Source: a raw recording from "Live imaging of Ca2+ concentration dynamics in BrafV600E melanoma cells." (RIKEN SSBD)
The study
The authors ask what triggers Ca2+ transients in mouse tumour cells, which they use as a proxy for prostaglandin E2 secretion. The collection includes intravital movies of tumours under different conditions, such as host type and tumour age, as well as recordings of cultured cells and whole-mouse bioluminescence.

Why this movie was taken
It is a baseline recording before any treatment; a second movie in the record has the same caption. A subcutaneous tumour of parental BrafV600E melanoma cells expressing GCaMP6s is filmed by two-photon microscopy (930 nm) in a skin flap of an anaesthetised mouse. Green is GCaMP6s, brighter when cytosolic Ca2+ rises, though steady brightness can also reflect expression level or autofluorescence. Blue is second-harmonic signal, mainly collagen. Channel identities are inferred. Single optical plane, 0.552 µm per pixel (field about 283 µm wide), 151 frames, one every 6 s, 0 to 901 s. No stimulus or drug is recorded; tumour age is not recorded (usually 3-5 days). Frames are smoothed, with fixed contrast per channel. Tissue motion and focus drift are not corrected, so shifts, streaks, doubled edges or cells leaving the plane can be artefacts.

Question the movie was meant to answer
Without treatment, does the GCaMP6s signal of tumour cells change over 15 minutes, and if so in which cells, when and for how long?

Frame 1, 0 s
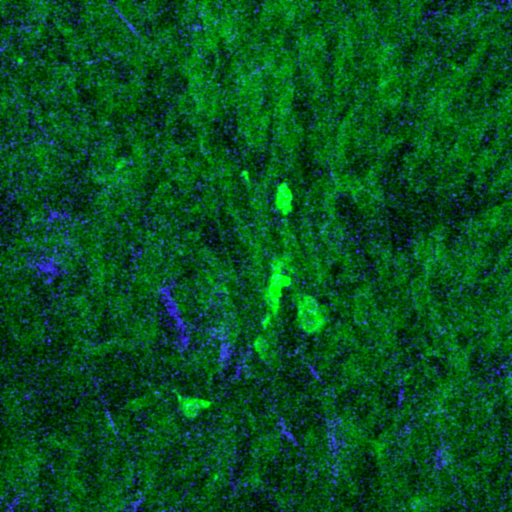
This is a young melanoma growing under mouse skin: densely packed BrafV600E tumour cells threaded with host collagen. The tumour cells carry GCaMP6s, a cytosolic sensor that brightens when it binds Ca2+. Cells normally hold cytosolic Ca2+ near 100 nM by pumping it into the ER and out across the plasma membrane; a receptor signal through IP3, or opening of membrane channels, can raise it for seconds to minutes. In other cells, such a rise activates cytosolic phospholipase A2, which frees arachidonic acid for prostaglandin E2 synthesis, hence its use here as a proxy for secretion. The recording asks whether untreated tumour cells fire such transients on their own.

At the start, most of the tumour gives low, uniform GCaMP6s signal in faint elongated streams, consistent with tightly packed cells at resting Ca2+. A few cells stand out: a compact one, an irregular elongated one below it, a rounded neighbour about 15–20 µm across, and a triangular cell with thin processes. The rounded cell has a dimmer centre, probably its nucleus, from which GCaMP is usually excluded. Second harmonic shows only sparse, short collagen bundles. One frame cannot separate raised Ca2+ from high expression, or from autofluorescent dying or host cells; only a rise and fall over time would identify a transient.

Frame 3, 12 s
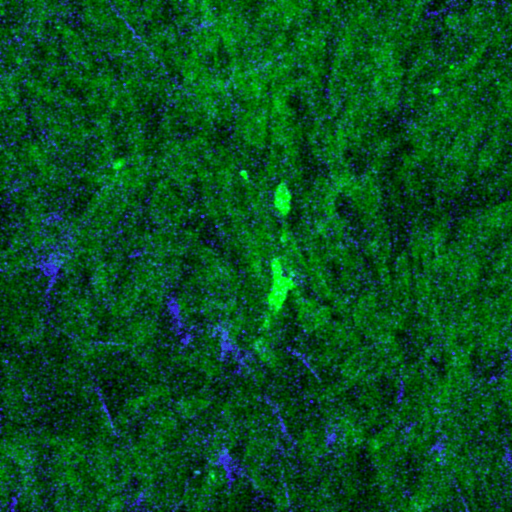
Two tumour cells appear to be coming down from high cytosolic Ca2+. The rounded cell beside the elongated one and the triangular cell, about 80 µm apart, both dim strongly by 6 s and nearly match the surrounding tumour by 12 s. At 6 s each still holds a faint version of its outline in place, as expected if the cell stays put while Ca2+ is pumped into the ER and out of the cell and GCaMP6s releases its Ca2+. If so, these are the tails of transients that began before filming, so their full duration is unknown.

The reading is provisional: collagen bundles also change over the same 12 s, so the plane has shifted slightly, and drift alone could dim both cells together. The compact and elongated cells stay bright, so any loss is selective; their steady signal could be sustained Ca2+, high expression or autofluorescence. The elongated cell's altered outline probably reflects the same shift rather than movement.

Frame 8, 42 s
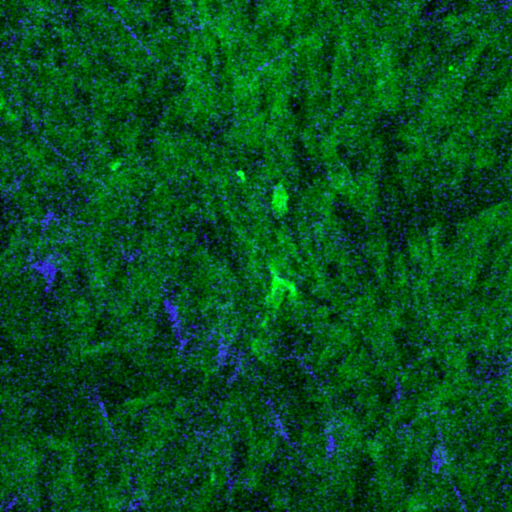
The elongated cell is now losing GCaMP6s signal too, probably because its cytosolic Ca2+ is falling as pumps return it to the ER and extracellular space. The loss runs over about 30 s: the cell body is still nearly saturated at 18 s, fades from 24 s, and by 42 s leaves mainly a forked outline with a side process. That is slower than the drop in the rounded and triangular cells, which have not brightened again. It weakens the earlier idea that this cell's signal was steady.

Drift remains a serious alternative. The side process becomes clearer as the body fades, which a different optical section through a branched cell would also produce, and collagen bundles keep changing. The compact cell dips at 18 s, recovers by 24 s, and ends somewhat dimmer, so its changes are within flicker. The small bright body beside it barely changes; it may be debris or a cell fragment. No new cell clearly fires, and most of the tumour stays at low signal.

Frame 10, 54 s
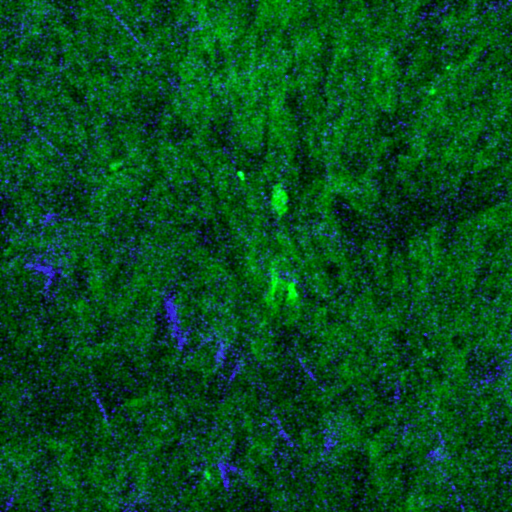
No tumour cell clearly starts a new Ca2+ transient in these 12 s, while the elongated cell's body goes on losing GCaMP6s signal at the same steady pace as before. That smooth decline through 42, 48 and 54 s is what continued Ca2+ clearance by pumps would give. Its side arm behaves differently: it had been brightening, nearly disappears at 48 s, and is bright again at 54 s, leaving two nearly separate arms about 10 µm apart. Cells rarely remodel this much in 6 s, and the resting tumour texture around the cell also changes at 48 s and mostly returns at 54 s, so a brief depth shift best explains the arm's blink. It does not explain the body's continuing loss. The arm's brightening could be a local Ca2+ rise, or a second cell beside the first.

The compact cell keeps its shape and brightness, so it shows no pulse; sustained Ca2+, high expression and autofluorescence all remain possible. The rounded and triangular cells stay near the level of the surrounding tumour, with no repeat firing.

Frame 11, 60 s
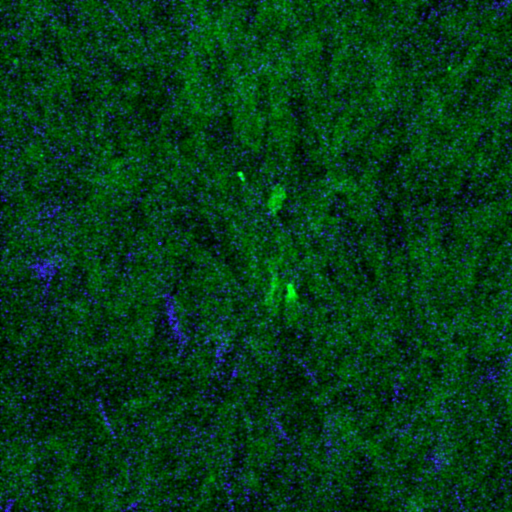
No tumour cell fires in these 6 s, and the dimming seen everywhere is not a cellular response. Resting GCaMP6s signal falls by about a fifth in one step, evenly across the field, and second harmonic falls with it; collagen does not respond to Ca2+, so excitation or detection has most likely been lowered. The compact cell dims by the same proportion as the tumour around it, which leaves no sign of Ca2+ clearance in that cell over this step.

The two arms of the elongated cell behave differently against this background. One stays near saturation despite the weaker signal, so its Ca2+ is still high or rising, or its expression is strong. The other fades slightly more than the field, consistent with continuing Ca2+ clearance in the original cell body. Unequal Ca2+ in two arms is possible, but arms at different depths, or belonging to two separate cells, explain it as well. The rounded and triangular cells remain quiet.

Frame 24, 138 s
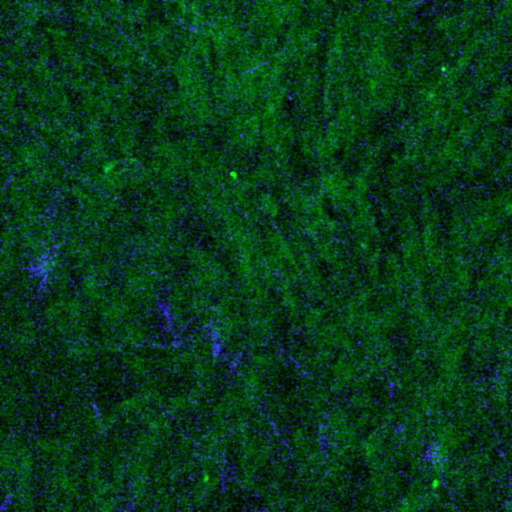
The two cells still bright at 60 s now lose their signal in place, most likely as pumps return cytosolic Ca2+ to the ER and out of the cell. The compact cell fades smoothly, keeps its outline, and falls to less than half of its 60 s contrast by 138 s, while the resting tumour around it holds level. The remaining bright arm stays near saturation to about 90 s, is roughly halved by 114 s and is nearly gone by 138 s. Their different time courses suit separate Ca2+ declines, and would mean the compact cell's signal was sustained Ca2+ rather than just high expression. New fibres at 138 s and tiny bright bodies appearing elsewhere suggest a small depth change, so some loss from the plane remains possible.

A small body, about 7 µm long and 95 µm from the compact cell, flickers rather than fires: it is bright at 72 s, dim at 78 s, bright again at 84 s and dim at 90 s, and it was already visible before 60 s. Such single-frame changes suit a cell tip or fragment crossing the plane as the tissue moves, although very short Ca2+ rises cannot be excluded.

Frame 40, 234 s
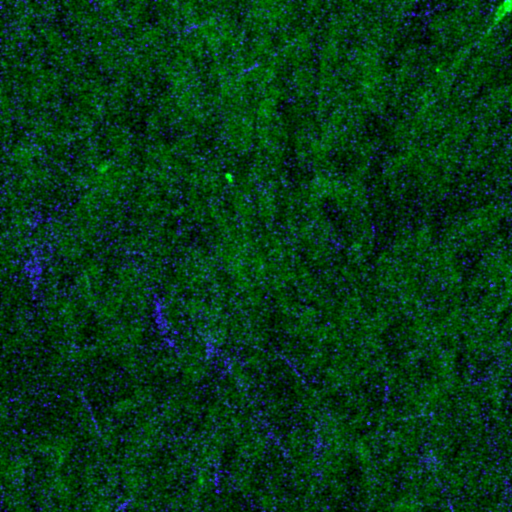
Three tumour regions now brighten in turn, the strongest evidence so far that untreated cells raise cytosolic Ca2+ on their own. A curved, tapered cell, lying along the edge of the triangular cell seen at 0 s, brightens twice. Its body is dark at 138 s, bright at 144 s and dim again at 150 s, when a stretch in line with its tapered end is brighter; the body then rises from 162 s, peaks at 168 s and is nearly gone by 204 s. Two bursts of store release or entry, about 24 s apart, would give this, and the bright stretch may belong to the same cell or to a neighbour. A compact body within its curve is bright from 156 to 192 s. A slender cell about 95 µm away brightens from 168 s, stays bright from 186 to 216 s and is lost by 234 s. At the tumour field's edge, a cell with a long process appears at 186 s and remains bright at 234 s.

Different durations, roughly 30 to 60 s, suit separate episodes of Ca2+ release or influx followed by pumping; the staggered onsets give no evidence of a spreading wave. Depth drift still matters, since a collagen bundle near the curved cell weakens at 168–186 s and then returns. The slender cell, however, stays bright through those collagen changes, making drift alone less likely there. Most of the tumour remains at low signal.

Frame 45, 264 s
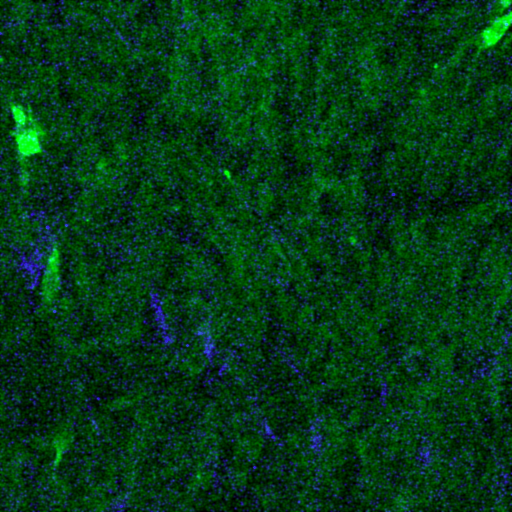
Several tumour sites raise Ca2+ within the same few seconds. A polygonal cell with a smaller bright body and process beside it lifts off the background at 246 s, is near saturation by 252 s and stays there at 264 s. A spindle-shaped cell beside a collagen patch, about 75 µm away, appears at 252 s, strengthens by 258 s and dims slightly by 264 s. A forked cell begins a slower, weaker rise at 246 s, and at the field's edge a cell body that was dark at 240 s fills with signal between 246 and 258 s, beside the process that was bright earlier.

The tissue slides about 2 µm within the plane at 246 s, just as the first of these cells brightens. Resting tumour texture and the main collagen bundles remain recognisable across the slide, so a change of depth alone is an unlikely cause, and fast Ca2+ entry or store release fits better. A shared trigger is possible: the movement itself might open mechanosensitive channels or release ATP, but this is a guess from one coincidence. The tissue between the sites stays dim, so no wave is seen.

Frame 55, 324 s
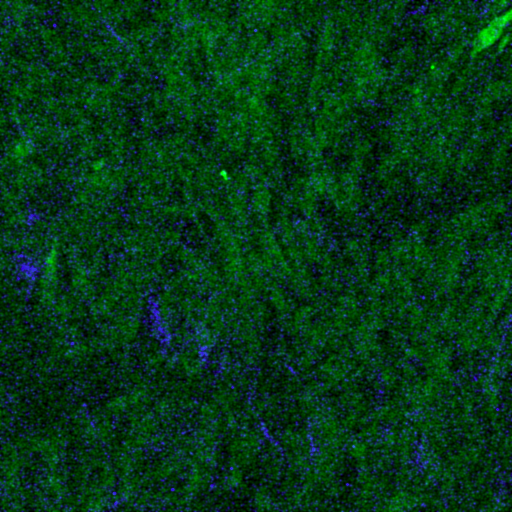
The two cells that fired together are returning toward resting Ca2+, which makes these the best-followed transients so far. The polygonal cell stays near saturation to 282 s, weakens from 294 s, then drops sharply between 312 and 324 s to a faint trace, an episode of roughly 70 s. That plateau probably reflects continuing Ca2+ entry or repeated store release balancing the pumps until the input stops. The spindle cell fades more gradually, apart from a brighter phase at 282–288 s, and is weak by 324 s. The neighbouring collagen patch and bundle persist, favouring Ca2+ clearance, although fine fibres appearing elsewhere at 306–312 s show that depth still varies.

As the polygonal body dims, a process below it brightens at 294–306 s, through local Ca2+ or a shifted section. The small flickering body, now about 40 µm from the polygonal cell, is visible again from 294 to 312 s; it is the same structure that blinked at 72–84 s, so this adds no new transient. The forked cell also fades. The edge cell remains bright, so sustained Ca2+ or high expression is possible there.

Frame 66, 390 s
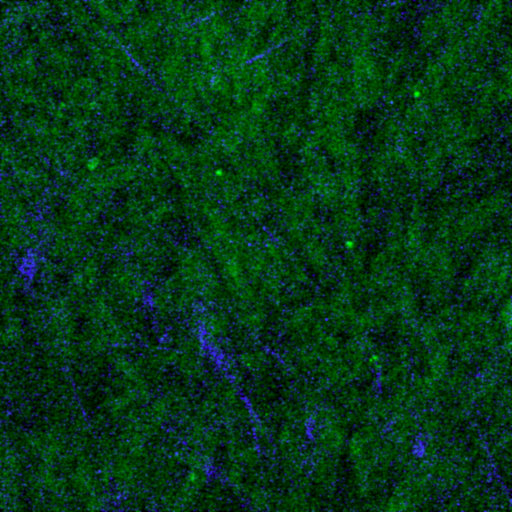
The tumour is returning to quiet, as the last bright cells fall to background and no large cell fires. The spindle cell is faint until 336 s and indistinguishable from its neighbours by 348 s, while the collagen patch beside it persists. That gives an episode of roughly 90 s, longer than the polygonal cell's, probably ending as Ca2+ input stops and pumps catch up.

The edge cell dims between 336 and 360 s and is gone by 366–372 s, about three minutes after it appeared. The early fading, with the main collagen bundles still in place, suggests falling Ca2+, but its final loss coincides with a depth shift: a long collagen bundle and fine fibres emerge, and different tiny bright bodies appear.

The small flickering body is bright at 336 s, gone at 342 s, and returns from 366 s as the plane shifts. It has behaved this way since early in the recording, going bright or dark within single frames, so motion through the plane explains it better than repeated firing.

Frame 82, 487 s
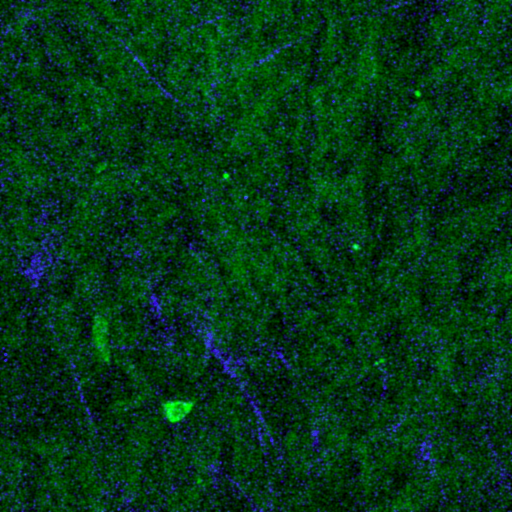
After about 45 s with no obvious firing, two tumour cells about 60 µm apart raise cytosolic Ca2+ in turn, and one of them has fired before. An elongated cell, roughly 25 µm long, is barely visible at 438 s, bright by 450–457 s, slightly weaker at 469 s and clearly dimmer at 487 s. Its outline stays almost unchanged as it fades, and the neighbouring collagen bundles persist, making this one of the best cases for real Ca2+ clearance rather than depth drift. The fast rise and slower fall suit a burst of store release or entry, followed by pumping; the episode is not yet over.

A triangular cell, indistinguishable from its surroundings at 469 s, is faint at 481 s and near saturation by 487 s, as the tissue slides about 1.5 µm within the plane. It has the same position and outline as the triangular cell that was dimming at 0–12 s, so one cell has probably produced two Ca2+ rises about eight minutes apart. That supports reading the early loss as the tail of a transient, and shows the cell stayed able to clear and reload. Its dimmer centre is probably the nucleus, as expected for a cytosolic sensor in an intact cell. The tissue between the two cells stays dim, so the delay gives no evidence of a wave.

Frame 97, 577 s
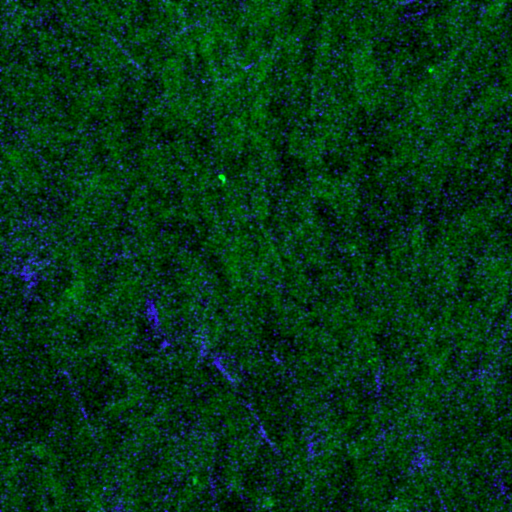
Two tumour cells complete Ca2+ episodes of roughly a minute, and a third brightens after them. The elongated cell keeps fading in place and blends into its neighbours by 517 s, as expected once Ca2+ input stops and pumps catch up. The triangular cell holds near-saturating GCaMP6s signal through 517 s, is only slightly weaker at 529 s with a process visible, and falls to background by 547 s. Its plateau probably reflects continuing entry or store release balancing the pumps. Collagen shifts at 547 s, but by 565 s the main bundles again resemble those at 529 s while the cell stays dim, favouring Ca2+ clearance over loss from the plane.

A rounded cell about 30 µm from the elongated one brightens at 547 s, peaks on one side at 565 s and is faint by 577 s. Its end coincides with another tissue shift, so that transient is less certain. Sequential firing could reflect a local shared signal, but no wave crosses the dim tissue between these cells.

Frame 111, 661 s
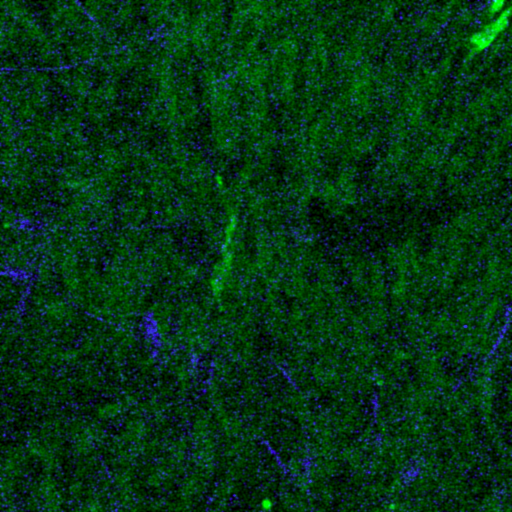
A slender tumour cell, about 50 µm long, enters its second rise in cytosolic Ca2+, and the region at the field's edge that was bright at 186–360 s rises again near the end. The slender cell has the same position and outline as the one that brightened at 168–222 s, so its two episodes start about seven minutes apart and reach similar brightness. It is indistinguishable at 589 s, faint along its length at 607 s and clearer by 619 s. Its upper half is brightest at 631–649 s, before the signal evens out along the cell by 661 s. Collagen nearby shifts but persists from 607 to 649 s, so slow Ca2+ entry or store release roughly matched by pumping is plausible. The uneven signal could be local Ca2+ or a tilted section through a long cell.

The edge cell and a smaller body beside it show only a trace at 649 s but approach saturation by 661 s, about 190 µm from the slender cell. Fast Ca2+ release or influx fits. However, the plane moves in depth between 649 and 661 s, as new collagen fibres appear and the tiny bright bodies change, so tissue movement may have helped bring it into view. Repeated rises in the same cells point to an intrinsic tendency to fire, perhaps through stores that refill between episodes. No wave links the two.

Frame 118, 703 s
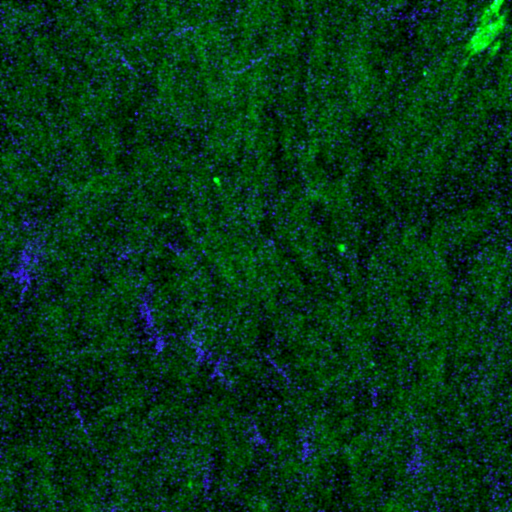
A spindle-shaped tumour cell, about 115 µm from the slender one, fires a fast Ca2+ transient. It is indistinguishable at 661 s, bright by 667 s and strong through 691 s, then only a faint outline at 697 s and gone by 703 s. The main collagen bundles persist across its onset, favouring rapid store release or entry over drift. Its faint full-length outline suits pumps clearing Ca2+ after about 30 s, but a nearby collagen bundle disappears at 697 s, so the tissue shift may have hastened its loss.

The slender cell weakens from 673 s and blends into its neighbours by about 691 s, while the collagen beside it remains, so its modest rise probably ended through Ca2+ clearance after roughly 80 s.

The edge group, one branched cell or several adjoining cells, stays near saturation throughout, even across the later shift. Sustained Ca2+ is likely there, with continuing input balancing the pumps, though high expression could contribute. The tissue between these sites stays dim, so no wave links them.

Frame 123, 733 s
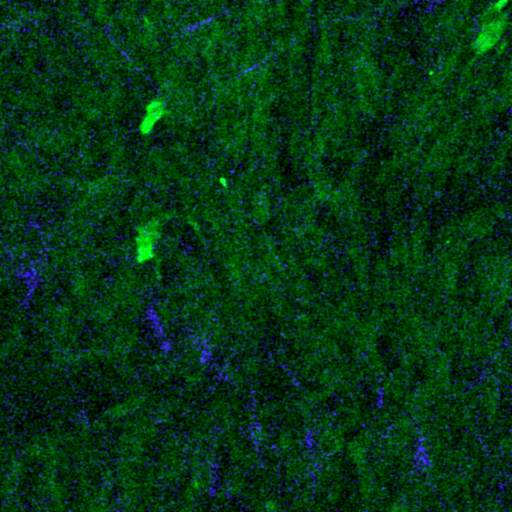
Two tumour cells about 70 µm apart enter Ca2+ rises almost together, after more than 20 s with no new firing cell body. Neither stands out at 721 s. By 727 s the upper cell is already bright, with a dimmer interior that may be its nucleus, while the lower one is only moderately raised. By 733 s the upper cell is near saturation throughout, and the lower one has brightened strongly, most at the end bearing a thin process. A separate thin process about 30 µm from the lower cell brightens earlier and is strongest at 721–727 s, just before the pair, so it may be a neighbour's local rise.

The tissue slides about 2 µm within the plane at 721 s, one frame before the pair lights up, and a little more at 733 s. Resting texture and the collagen below the cells remain recognisable, so rapid store release or entry fits better than a change of depth. The near-synchronous rises at 246–252 s also came with a 2 µm slide, so stretch, or a signal such as ATP released by it, could be a shared trigger; coincidence remains possible. The tissue between the cells stays dim, so no Ca2+ wave is seen.

The edge group begins to dim gradually from about 721 s and its trailing process fades at 733 s. Ca2+ clearance may be starting after roughly 75 s, although the tissue movement could contribute.

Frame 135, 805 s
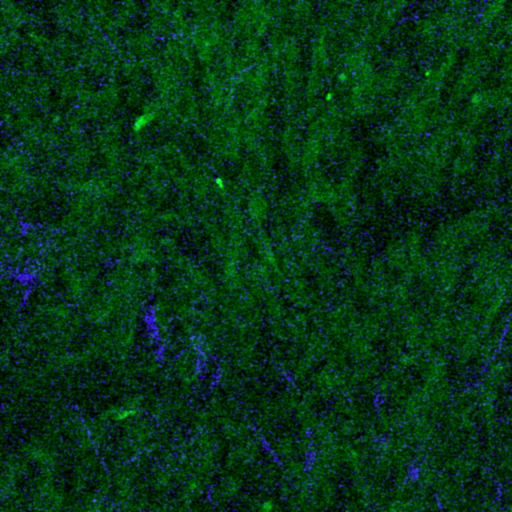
The two cells that fired together are returning toward resting Ca2+, but at different rates. The lower cell's body stays near saturation through 781 s, drops sharply by 793 s and is barely visible at 805 s, an episode of roughly a minute. Its thin process brightens by 745 s, after the body, and dims before it. Ca2+ may have reached the process late and cleared sooner, since a thin process has much membrane for its volume, though a tilted section could contribute. The collagen just below persists as the body fades, favouring clearance by pumps once input stops.

The upper cell loses signal from its upper end after about 757 s and is a small remnant at 805 s, almost 80 s after onset. A similar start but separate endings suggests each cell controls its own clearance, even if a trigger was shared.

The edge group shrinks toward the border and is gone by 769 s; clearance or movement out of view could explain this. About 165 µm from the lower cell, a slender process brightens weakly at 745–769 s, then fades. A spindle-shaped cell, faint earlier, rises modestly by 805 s.

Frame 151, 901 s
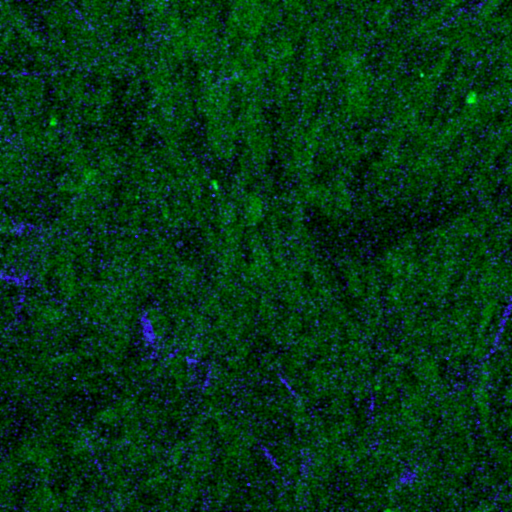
The tumour ends the recording near resting Ca2+, with one last short episode and no sustained firing. The upper cell's remnant weakens at 823 s and is gone by 835 s, roughly 100 s after onset, while the spindle-shaped cell fades over the same period and is lost by 853 s. The main collagen bundles persist, favouring Ca2+ clearance. A curved cell with a broad end, beside collagen near the field's edge, is dark at 823 s, bright from 829 to 841 s, dim at 847 s and nearly gone by 853 s. It keeps its shape and the collagen beside it stays, so a brief Ca2+ transient of about 20 s is likely, though a process passing through focus is not excluded.

Two small rounded bodies brighten and stay bright: one, about 50 µm from the upper cell, by 835 s; the other gradually until 883–901 s. At only 4–6 µm they could be debris or cell tips, and a widening dark gap elsewhere suggests slow depth drift.

Overall, untreated cells probably do fire: scattered episodes, mostly 20–100 s, with two near-synchronous groups but no visible wave. The triangular cell, the slender cell and the edge site each brightened twice, roughly seven to eight minutes apart. Most cells stayed quiet. Prostaglandin secretion itself was not measured here.

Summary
Tumour cells hold cytosolic Ca2+ low by pumping it into the ER and out of the cell. GCaMP6s brightens when store release or entry through the plasma membrane outpaces the pumps. In this untreated melanoma, most cells stayed near a low, uniform signal while scattered cells brightened. Two cells bright at 0 s dimmed by 12 s, and the elongated and compact cells faded in place by about 90 and 138 s; a single step in brightness of the whole field at 60 s affects both channels and is not cellular. Probable transients followed at 144–234 s, and at four sites together from 246–258 s, with the polygonal and spindle cells lasting roughly 70 and 90 s. A cell at the field's edge was bright from 186 to about 360 s. After a lull, cells fired between 438 and 577 s and between 607 and 703 s, including the triangular and slender cells for a second time. The edge site was bright again from about 655 to 769 s, a pair fired from 727 s, fading by 805–835 s, and a last brief rise came at 829–847 s. No wave was seen, and the field was nearly quiet at 901 s.

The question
The movie answers this partly. Untreated cells very probably do change Ca2+: a small minority brightened at scattered times, mostly for 20–100 s, with the edge cell bright for up to about three minutes, and at least three sites did so twice. The best evidence is at 246–348 s, 438–547 s and 727–835 s, when cells rose or faded in place while nearby collagen persisted. The early losses fit Ca2+ clearance, but their onsets were not seen, and the blinking arm at 48 s reflects a brief shift of plane. A small body that flickered in single frames is not counted as a transient. With one plane, steady brightness cannot be separated from high expression or autofluorescence, exact durations are uncertain, and the firing fraction cannot be counted. Prostaglandin E2 secretion was not measured; in MDCK cells only about one in ten transients led to a detectable response in neighbours [PMC10945702].

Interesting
1. The triangular cell, the slender cell and the edge site each brightened twice, about seven to eight minutes apart, with matching outlines. A companion untreated recording also has cells that fire repeatedly, one near 42, 348 and 666 s. A subset of cells may be prone to fire, with an interval set by store refilling or recovery of receptors. Confidence is high that the triangular and slender cells repeat, moderate for the edge site, and low for the cause. Longer, motion-corrected volume imaging, with ER refilling slowed, would test it.

2. Both near-synchronous groups began within about 6 s of a 2 µm slide of the tissue (246 and 721 s), and the triangular cell's second rise came with a smaller one (481 s), though another slide, at 463 s, had none. Pairs this close in space and time are not rare by chance: about 0.7 would be expected from some eighteen onsets, and two were seen. Four onsets within 6 s are less expected. Movement could trigger Ca2+ through stretch or released ATP, or bring cells into focus, or the match could be luck found after the fact. Confidence is low. Imposing small displacements, then blocking mechanosensitive channels or purinergic receptors, would test it.

3. Some episodes held near saturation and then dropped sharply (polygonal and triangular cells), while others faded gradually (elongated cell at 444–517 s). Ca2+ input may stop abruptly in some cells, or saturation may hide oscillations. Confidence is moderate for the shapes and low for the cause. Faster imaging at lower gain, with store-operated entry or IP3 receptors blocked, could separate these.

